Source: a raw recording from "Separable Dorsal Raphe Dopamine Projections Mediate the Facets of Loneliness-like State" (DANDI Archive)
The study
The authors image central amygdala neurons in freely moving DAT-Cre mice in a three-chamber arena, to ask how dorsal raphe dopamine input and social isolation affect the way these neurons represent social and non-social stimuli. Sessions were run group-housed, with or without red light on the dopamine axons, and after 24 h of isolation.

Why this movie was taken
It is one of many sessions, not chosen for its content. Male C400 (intermediate rank), isolated 24 h; dopamine neurons express ChrimsonR, but the red light is off. Neurons express GCaMP7f and brighten when active. One-photon miniature microscope through a GRIN lens. Left: spatially band-pass filtered, motion-corrected fluorescence. Right: same field, each pixel minus its 25th percentile in this clip, so steady brightness disappears. Any outer ring is the lens rim, which can flicker with motion; dark halos round active cells come from the filter. The clip lasts 59.7 s (200 frames, each averaging 6 raw frames, about 0.3 s), starting 7.0 min into a 16 min recording, by protocol with a juvenile mouse and an object present. Approach times and behaviour are not given; scale not recorded.

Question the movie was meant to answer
Which central amygdala cells change in brightness during this minute, when, and are the changes separate or shared?

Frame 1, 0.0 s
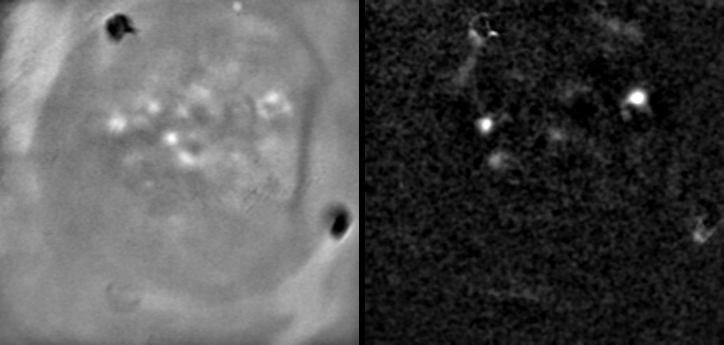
The central amygdala is a largely GABAergic nucleus whose neurons inhibit one another and project onward to regions that organise defensive, appetitive and social behaviour. Dorsal raphe neurons carrying the dopamine transporter send axons here, and some of them are glutamatergic, so they may act through more than dopamine (PMC9159529). In this male, isolated for 24 h, those axons carry ChrimsonR but receive no red light, so dopamine input should be mostly the animal's own; in other circuits, blue imaging light drove ChrimsonR terminals only minimally (PMC6066578). GCaMP7f reports the calcium that enters as a neuron fires, rising quickly and outlasting the spikes, so brightness stands for recent firing rather than single spikes. The session asks how the cells represent a juvenile and an object, though approach times are unknown here.

At the start, activity is sparse and uneven. Two neurons at opposite edges of the cell cluster are well above their own low baselines, a third near one of them is weakly raised, and a faint fourth patch lies between. The brightest pair in the middle of the cluster nearly vanishes once baseline is subtracted, so they are near their usual level; steady brightness could reflect tonic calcium, strong GCaMP expression or good focus. Two cells being high together in one frame does not yet show shared drive.

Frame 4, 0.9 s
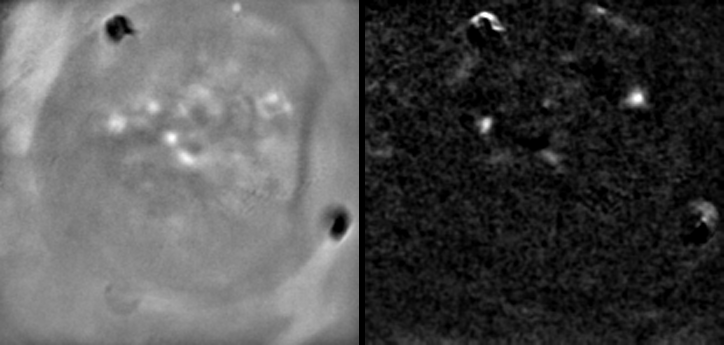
The lower cell of the central pair begins firing as the two strongly active edge neurons come down from their peaks. It is at baseline at 0.0 s, clearly raised by 0.3 s and still climbing at 0.9 s, so it starts on its own while the others dim. The crescents beside the fixed dark spots grow meanwhile, but those spots ride with the lens rim and the cells hardly shift, so displacement is an unlikely cause.

The edge neurons dim by about a quarter over 0.9 s yet stay well above baseline, and the weakly raised neighbour falls to about half. This pace suits calcium being pumped out and unbinding from GCaMP7f after firing slows, though continued weaker firing could also prolong the signal. Their bursts began before the clip, so the movie cannot say whether they started together. Overlapping decays are weak evidence of shared input, because the indicator's kinetics give unrelated cells similar tails. The faint patch between them fades.

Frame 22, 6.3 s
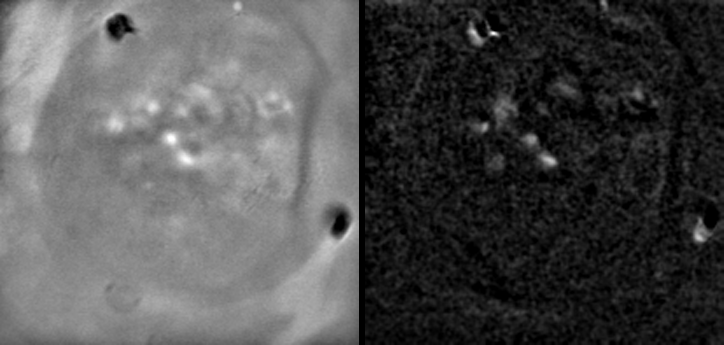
The cells follow different courses, which argues against one common drive setting their firing. The left-hand edge neuron dims until about 2.1 s, jumps by 2.7 to 3.0 s and then decays. A passive calcium tail cannot rise again, so this cell probably fired a second burst. Its opposite number shows no such jump: it holds a shoulder to about 2.4 s and then falls, still near a third of its opening level at 5.4 s.

The lower central cell reaches its own peak at 1.5 s, at that moment as bright as the left-hand neuron above baseline, and then declines slowly, still at over half its peak near 6 s. That is a real, sustained response with its own timing. Above it, a thin angled line flashes at 2.1 s and a blurred streak on the same path returns from about 4.5 s; the path is dark at rest, so it is probably a vessel rather than a neuron.

By 6.3 s a soft patch beside the left-hand neuron has risen over about 0.9 s, which suggests activity in a deeper source. The upper central cell brightens only slightly, while parts of the cell field shift, so its apparent joining is doubtful.

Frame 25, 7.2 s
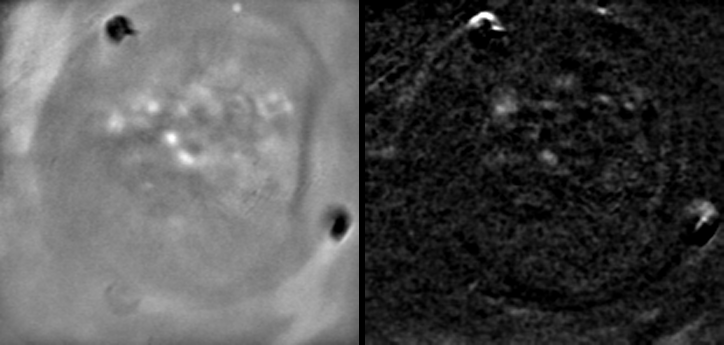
The cells go their separate ways after 6.3 s, so they probably did not share one burst of drive. The left-hand neuron's small signal is the tail of its second burst: it falls smoothly from before 6.3 s to a trace at 7.2 s, as calcium clears. The upper central cell's slight rise is lost by 7.2 s; the cell field itself was distorted at 6.3 to 6.6 s, so this cell may not have fired at all.

Two signals are steadier. The lower central cell holds at about half its earlier peak from before the distortion until after it, so modest firing probably continues there. The soft patch beside the left-hand neuron also holds nearly steady, while that neuron is dim. It therefore cannot be mainly light scattered from it, and its blurred outline suggests a deeper neuron or neuropil.

The streak near the top of the cluster is sharpest at 6.6 s and follows a dark vessel path, so it is more likely vascular than a burst.

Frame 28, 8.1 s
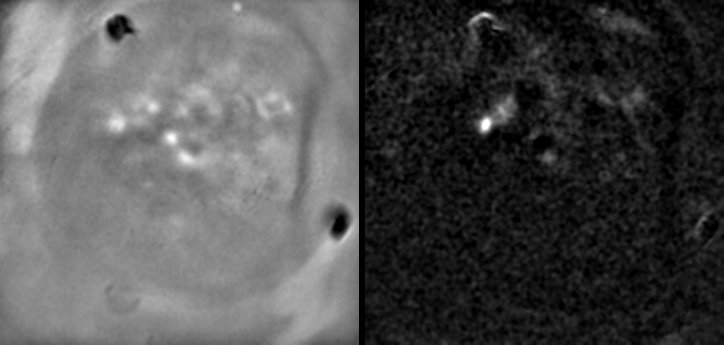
The left-hand edge neuron begins a new burst, its third elevation in this clip. Only a residue remains at 7.5 s; its signal appears at 7.8 s and is the strongest in the field by 8.1 s. That steep rise suits calcium entering with a cluster of spikes. The cells stay aligned across these frames, so movement is an unlikely cause.

The burst is not wholly private. The soft patch beside the neuron, already raised on its own, nearly doubles over the same 0.6 s. Since it was bright while the neuron was dim, it is probably a separate source, and the joint rise suggests a local input reaching both, although scattered light adds a little. The lower central cell does not join; it continues its slow decline. The opposite edge neuron's area shows a faint, diffuse rise at 8.1 s, too weak to call firing yet. Repeated bursting could reflect recurring excitatory input or release from local inhibition, but the movie cannot separate these or link the burst to the juvenile or object.

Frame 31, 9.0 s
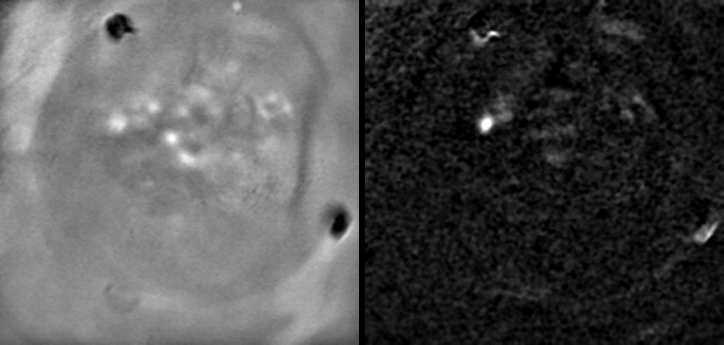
The left-hand neuron reaches the peak of its third burst and starts to decline, so its main volley of spikes was short. Its signal peaks at 8.4 s, the highest it has reached so far, and is about a tenth lower by 9.0 s. The flat look of the subtracted signal is only its display ceiling. Such a shallow fall leaves room for weaker firing after the peak, because calcium with no further entry would usually clear faster. The crescents at the dark spots change sides between 8.1 and 8.4 s without disturbing the neuron.

The soft patch beside it also peaks at 8.4 s but then loses about 40% by 9.0 s, while its neighbour stays high. That shared peak followed by divergence argues against the patch being only scattered light, and fits a separate neuron or neuropil recruited by an overlapping input. The lower central cell fades further. The opposite edge neuron's area stays faintly raised but goes no higher, so the rise hinted at 8.1 s did not become a burst.

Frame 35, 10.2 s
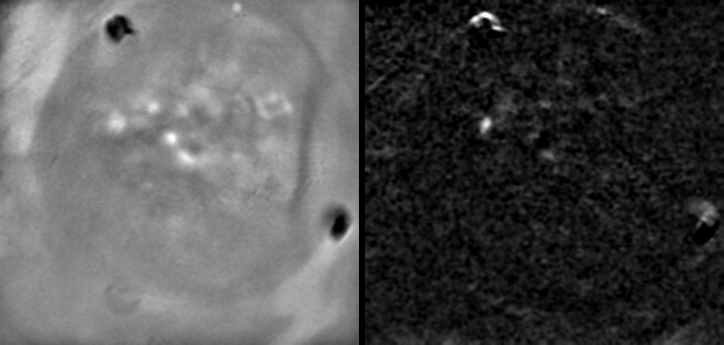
The left-hand neuron is coming out of its third burst. It falls steadily from its 8.4 s peak, with no plateau, and is near half by 10.2 s. A half-decay of about 2 s is several times slower than the roughly 0.3 s reported for GCaMP7f responses in fly neurons (PMC10060165), so firing probably tapered off rather than stopping at once, though a large calcium load can also slow the fall. The decline is already under way before the rim slips between 9.6 and 9.9 s, and the cells themselves hardly shift then.

The lower central cell departs slightly from this course: it dips at 9.3 s and recovers a little from 9.6 s, which may be modest renewed firing. The opposite edge neuron's faint signal sinks towards background without a burst.

The soft patch lingers to about 9.9 s and is nearly gone by 10.2 s. It has now risen and fallen with its bright neighbour once, but on a faster course, so partly shared drive to two sources remains the simplest reading.

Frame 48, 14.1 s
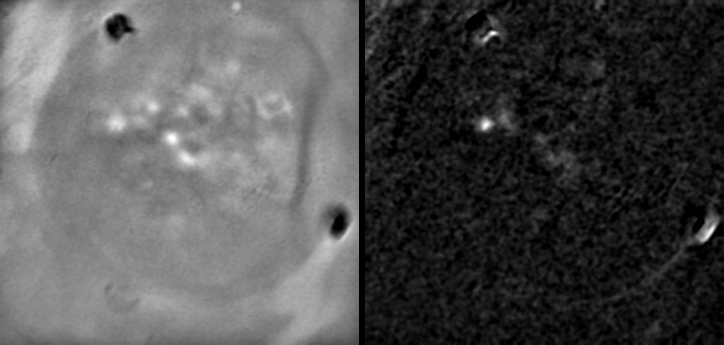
The left-hand neuron finishes its third burst and starts a fourth, so its firing comes in repeated episodes. Its signal decays from 10.2 s to near background by 12.0 s, as expected once calcium is cleared, then returns clearly by 13.5 s and is stronger at 14.1 s. The cells stay aligned throughout, so movement explains neither the onset nor the gain.

The central pair follows a different schedule. The upper cell brightens from about 11.1 s and the lower one steps up at 12.0 s, and both stay modestly raised through 12.9 s, while the left-hand neuron is at its trough. By 13.5 s the upper cell has faded, leaving a diffuse glow around and beyond the lower one, perhaps neuropil or deeper cells. Reciprocal inhibition could produce this offset, but so could separate inputs.

The soft patch returns with the fourth burst, already rising at 13.2 s. It has also been bright while the neuron was dim, so partly shared local activity is likelier than scattered light alone.

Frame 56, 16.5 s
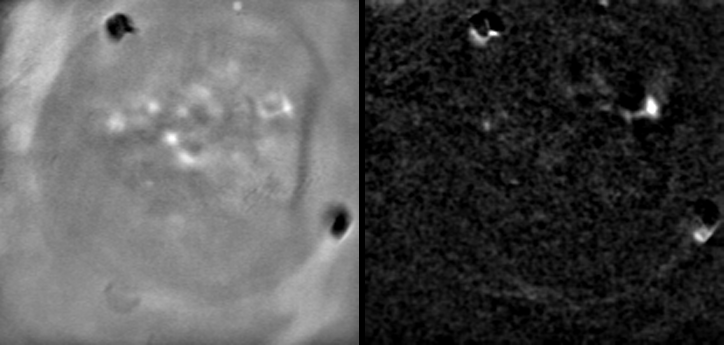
A second cell at the opposite edge starts a steep burst while the left-hand neuron is fading, so their onsets are separate here. It is not the opposite-edge neuron that was active when the clip opened: its signal sits about one spot width away, on another bright part of the same ring-like group, and that earlier neuron stays at baseline. The new cell shows only a weak trace at 16.2 s and is the strongest signal in the field by 16.5 s. A jump within about 0.3 s fits calcium entering during a tight cluster of spikes. The cells stay aligned across that step, so displacement is unlikely. A thin signal joins the bright spot to a weaker one beside it, either part of the same cell, an active neighbour or a vessel. The faint haze further off may be neuropil or scattered light.

The left-hand neuron's fourth episode peaks around 14.1 to 14.4 s and then decays, already weaker by 15.0 s. The upper central cell takes no clear part. Its lower partner stays weakly raised to 15.6 s and has nearly settled by 16.2 s, so neither was joining the new burst.

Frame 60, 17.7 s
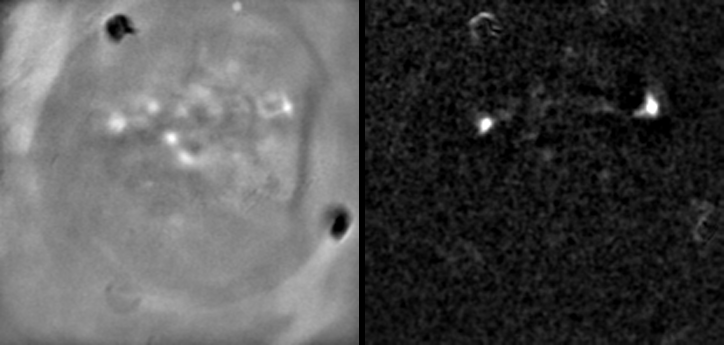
The left-hand neuron starts a fifth burst while the second opposite-edge cell is coming down from its own, so the two are strongly active together but with staggered onsets. The opposite cell peaks at 16.8 to 17.1 s and has lost about a fifth of its signal by 17.7 s; the left-hand neuron is at its trough at 16.8 s, clearly raised at 17.1 s and at its peak at 17.7 s. The cells stay aligned, so displacement is unlikely to explain either rise. Sequential recruitment by one input or chance overlap would look alike; the central pair joins neither.

Thin, angular lines appear between the cells at 16.8 s, change pattern by 17.1 s and are mostly gone by 17.4 s. They run along paths that are dark at rest and last less than a GCaMP7f transient should, so they are probably capillaries brightening as light-absorbing red cells shift. The thin signal linked to the opposite cell at 16.5 s divides in the same way: its near end dims with the cell and is probably its own process, while its far end is gone by 17.7 s and may be vascular.

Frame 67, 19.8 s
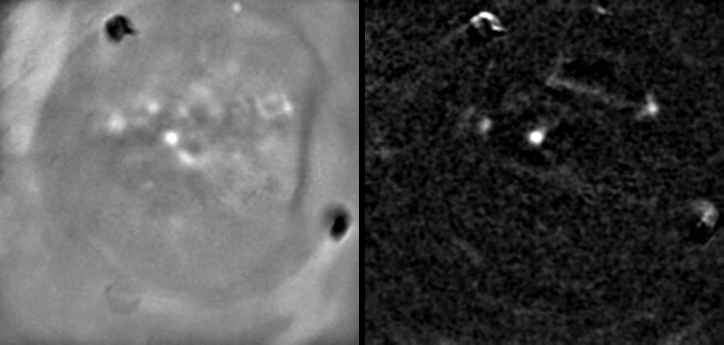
The upper cell of the central pair fires its first strong burst of the clip, while both edge cells are already decaying, so the lead passes to a cell that had stayed out of their overlap. It shows at most a faint trace at 19.2 s, stands out by 19.5 s and is the strongest signal in the field by 19.8 s, fitting calcium entry during clustered spikes. The lens rim shifts as it rises, but the cell stays in place and its equally bright lower partner gains nothing, so displacement is unlikely.

The edge cells have both lost half or more of their peaks by 19.8 s, the opposite one from about 17.1 s and the left-hand one from 17.7 s, matching their staggered onsets. Haze on the left-hand neuron's outer side appears by 18.3 s as that cell dims, which suggests neuropil or a deeper cell rather than only scattered light.

At 19.8 s a thin, angled line appears, running towards the opposite cell along a path that is dark at rest. A capillary changing its blood content is likelier than a neurite.

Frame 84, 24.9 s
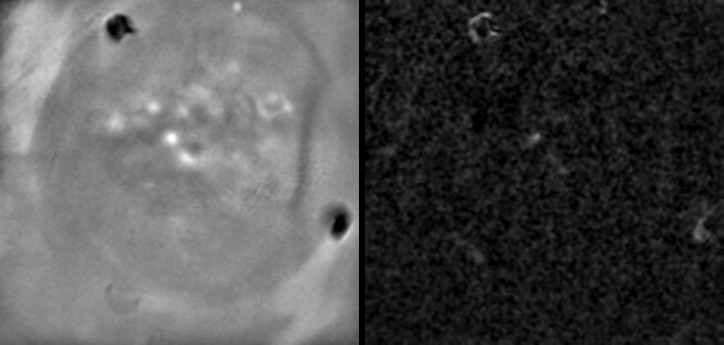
The cluster settles into its quietest state so far as the recent bursts wind down without a new strong one. The upper central cell falls gradually from its 19.8 s peak, taking about 4 s to halve, and is still weakly raised at 24.9 s. That tail is long for GCaMP7f after a brief spike cluster, so weaker firing probably continued for part of it. The cells stay aligned throughout, so movement does not explain it. Both edge cells continue to fade, and neither stands out by 24.0 s.

The lower central cell steps up at 20.4 s and remains weakly raised at 24.0 s, which suggests modest firing that begins after its partner's burst and overlaps its decay.

The angled line breaks into a branching pattern at 20.7 s and is gone by 21.6 s, which again fits a vessel. A soft patch near the branch behaves differently: it builds from about 20.4 s, brightens to a peak near 23.4 s, when the line has gone, and is lost by 24.9 s. A deeper neuron is therefore likelier there than lingering vascular contrast.

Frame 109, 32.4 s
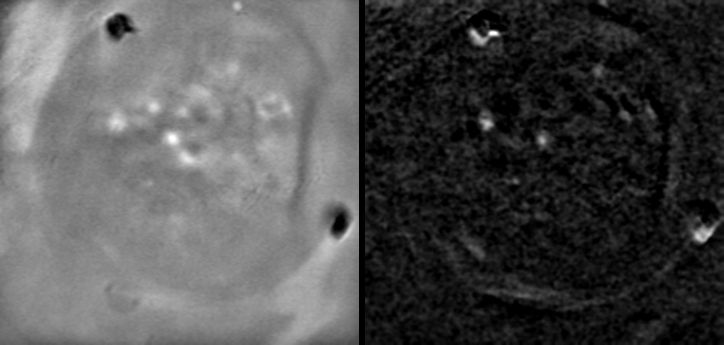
The cluster falls quiet, then the left-hand neuron fires its sixth clear burst, largely alone. The lull is deepest at 27.0 to 28.8 s, quieter than at 24.9 s, with no cell clearly above baseline. Weak patches at 26.1 s vanish by 27.3 s, too briefly to count as firing.

The left-hand neuron turns on at 29.1 s, climbs for about 0.9 s to a peak at 30.0 s as high as its strongest earlier burst, and is still high at 31.2 s. The climb in steps over several frames suggests spiking that continued through the rise. It is much weaker by 32.4 s. A thin extension toward its neighbour at 30.0 s fades within about 0.3 s while the cell stays near its peak, which fits vascular contrast or a focus change better than a neurite sharing the burst.

The upper central cell carries only a slight rise at 31.2 to 31.8 s. It looks clearer at 32.4 s, but the cells themselves shift in that frame and displaced edges appear at the opposite group, so firing is doubtful. The opposite-edge cells do not join.

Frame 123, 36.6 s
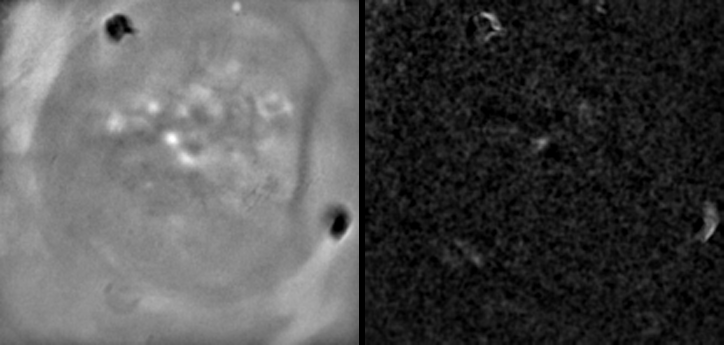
Activity shifts weakly toward the top of the cluster as the left-hand neuron finishes its sixth burst, whose residue shrinks through 33.9 s and is lost by 35.1 s. The diffuse patch at the top is raised at 33.0 and 33.9 s, nearly fades at 34.5 s and returns at 35.1 s. A second soft patch just below it appears by 33.9 s and is clearest at 35.1 s, when the two are raised together. The crescents keep one side throughout, so sideways displacement explains this poorly. Both patches are probably deeper neurons or neuropil with brief, possibly shared input. However, both nearly vanish by 36.0 s, fast for strong GCaMP7f transients, so small focus changes could contribute.

The upper central cell is already lost at 33.0 s under similar crescents, so the firing I called likely at 32.4 s was at most very brief. Its weak return at 36.6 s comes with a crescent flip and a dark edge beside it, which suggests displacement. The opposite edge neuron stays quiet.

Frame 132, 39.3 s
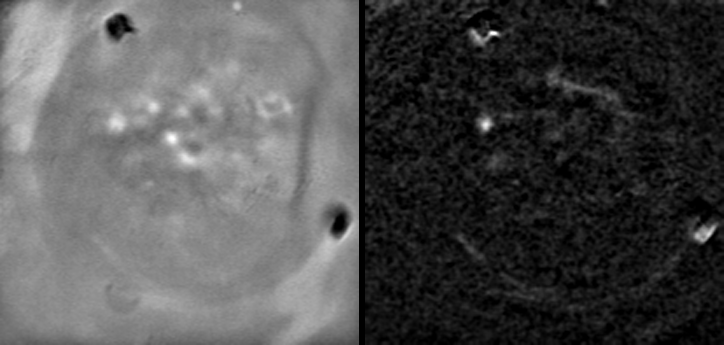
The left-hand neuron fires its seventh clear burst, again without the other main cells. The cluster is almost silent at 37.2 to 37.8 s, apart from a faint patch at the top. The neuron stands out by 38.4 s, peaks at about 38.7 s and is still high at 39.3 s, reaching only about 60% of its strongest burst. The cells stay aligned meanwhile, so this is real calcium.

A nearby soft patch leads it slightly: it is already bright at 38.1 s, when the neuron has barely begun to rise, stays high to 39.0 s and then fades. Scattered light cannot precede its source, so this is probably a separate deeper cell or neuropil. The close onsets suggest an input shared by these two, a pairing also present when the clip opened, though two overlaps could be chance.

A faint line leads from the neuron towards its neighbour at 38.4 s, recalling the one at 30.0 s; it could be a neurite or vessel. The line higher up changes from upright to angled between 39.0 and 39.3 s along paths that are dark at rest, probably a capillary changing its blood content.

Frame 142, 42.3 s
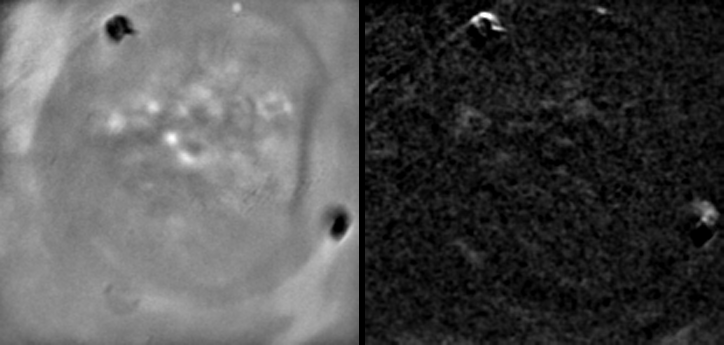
The left-hand neuron comes out of its seventh burst and no other main cell takes over, so the cluster drops back towards quiet. Its signal is already weaker by 39.9 s, dims further at 40.2 and 40.8 s, and is only a trace at 41.4 to 41.7 s. That gradual tail fits calcium clearance and GCaMP7f unbinding after firing slows. The ragged glow beside it at 42.3 s lies on its outer side and is already building at 42.0 s, before the crescents at the dark spots flip, while the neuron itself keeps falling. It is therefore probably a separate deeper cell or neuropil becoming active rather than displacement or an eighth burst.

Near the top of the cluster, a diffuse patch rises briefly at 40.2 s. The soft patch below it is faint at 40.8 s, clearer at 41.4 to 41.7 s while the crescents are weak, and still discernible at 42.3 s. This suggests modest activity in a deeper neuron or neuropil, offset from the left-hand burst.

The angled line is gone by 39.9 s with the crescents little changed, which favours a capillary over movement alone.

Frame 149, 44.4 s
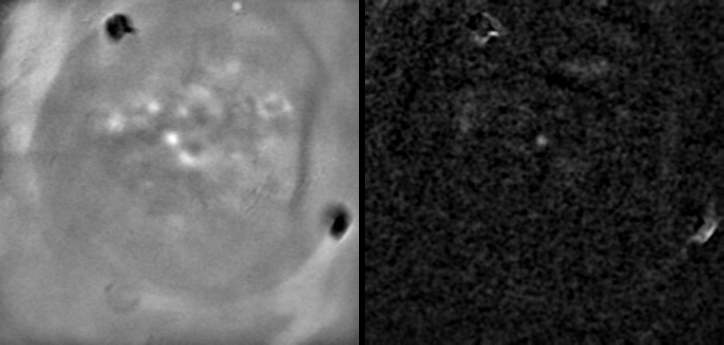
The cluster stays in its lull, with only weak, local signals and no shared burst. The haze on the outer side of the left-hand neuron tightens into an elongated patch by 42.9 to 43.2 s, then weakens by 43.8 s. The neuron itself is near baseline, so a deeper cell or neuropil is probably modestly active there, as suggested at 18.3 s.

A separate soft patch beside the lower central cell emerges at 43.2 s, is clearest around 43.2 to 43.8 s and fades by 44.4 s, so out-of-focus activity is plausible.

At 44.4 s a compact signal stands out at the inner edge of the upper central cell, after a trace at 44.1 s. The cells hardly shift in these frames, so displacement is unlikely; a small calcium event in this cell or one overlapping it is the simpler reading, though one bright frame does not show a burst. The thin line near the top at 44.1 s blurs within one frame and follows the same dark path as the earlier flashes, fitting a vessel better than a calcium transient.

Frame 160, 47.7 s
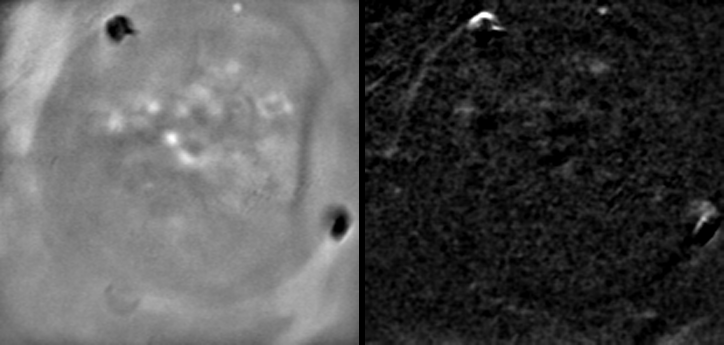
The cluster stays in its lull, with no main cell starting a clear burst and only weak activity in soft, probably out-of-focus sources. The haze on the outer side of the left-hand neuron climbs to a second, slightly higher peak at 45.6 s and then declines over about 2 s, a course that fits a real calcium transient in a deeper cell or neuropil. The diffuse patch at the top of the cluster is weaker at 45.6 s, then strengthens by 47.1 s and remains at 47.7 s. Their peaks differ, so these two sources look separately driven.

The upper central cell's compact signal fades smoothly from 44.4 s to 45.6 s, builds again from 46.5 s to 47.1 s and is gone at 47.7 s. The cells hardly shift while it comes and goes, so small, brief firing is likelier than displacement, although it stays far below this cell's 19.8 s burst. The patch below the top one appears only at 45.0 s, too briefly to count. Nothing suggests shared drive.

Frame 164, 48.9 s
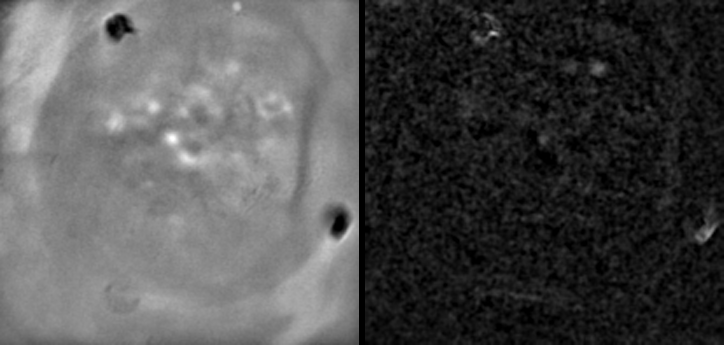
The cluster stays in its lull, with the main neurons not bursting and one soft source at the top holding weak but sustained activity. That patch stays raised from 47.7 to 48.9 s and looks more compact by the end, although the crescents at the dark spots change shape and shrink. Displacement therefore explains it poorly, and a slightly deeper neuron firing modestly now seems more likely than a focus change.

Other soft sources are briefer. The patch below the top one emerges at 48.0 s, is clearest at 48.3 s and is lost by 48.9 s; the one beside the lower central cell also peaks at 48.3 s. The haze outside the left-hand neuron is weakly raised then too. This overlap could reflect a small shared input to neuropil, but the field is still moving and all three fade within about 0.6 s, so a change of focus is as plausible.

At 48.9 s the upper central cell shows only a faint trace, too weak to call firing.

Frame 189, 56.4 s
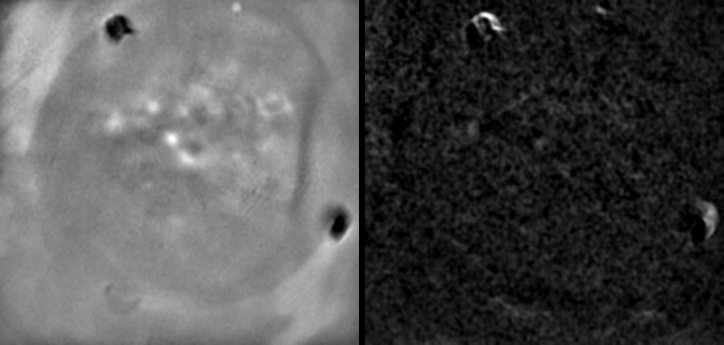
The cluster stays almost silent, and the left-hand neuron has now gone about 15 s without a clear burst, its longest pause in the clip. It stays within a tenth of its peak brightness of baseline through the whole interval, so no comparable burst was missed. The main cells remain visible at their usual brightness, so a gross loss of focus does not explain the silence. Reduced excitation or stronger local inhibition could produce it, but the movie cannot tell which, or link it to behaviour.

A few weak events break the quiet. The soft patch near the left-hand neuron, which led its seventh burst, rises briefly at 49.2 s without the neuron following. The top source is only a diffuse trace by 50.1 s and lost by 51.3 s, as expected if modest firing stopped. A faint signal near the second opposite-edge cell at 50.1 s does not develop into a burst. At 54.9 s the angled vessel path flashes again for one frame.

Haze near the left-hand neuron's outer side is weakly raised at 54.0 and 56.4 s, so slight activity there is plausible. The upper central cell shows a trace at 54.6 and 56.4 s, but firing is unproven.

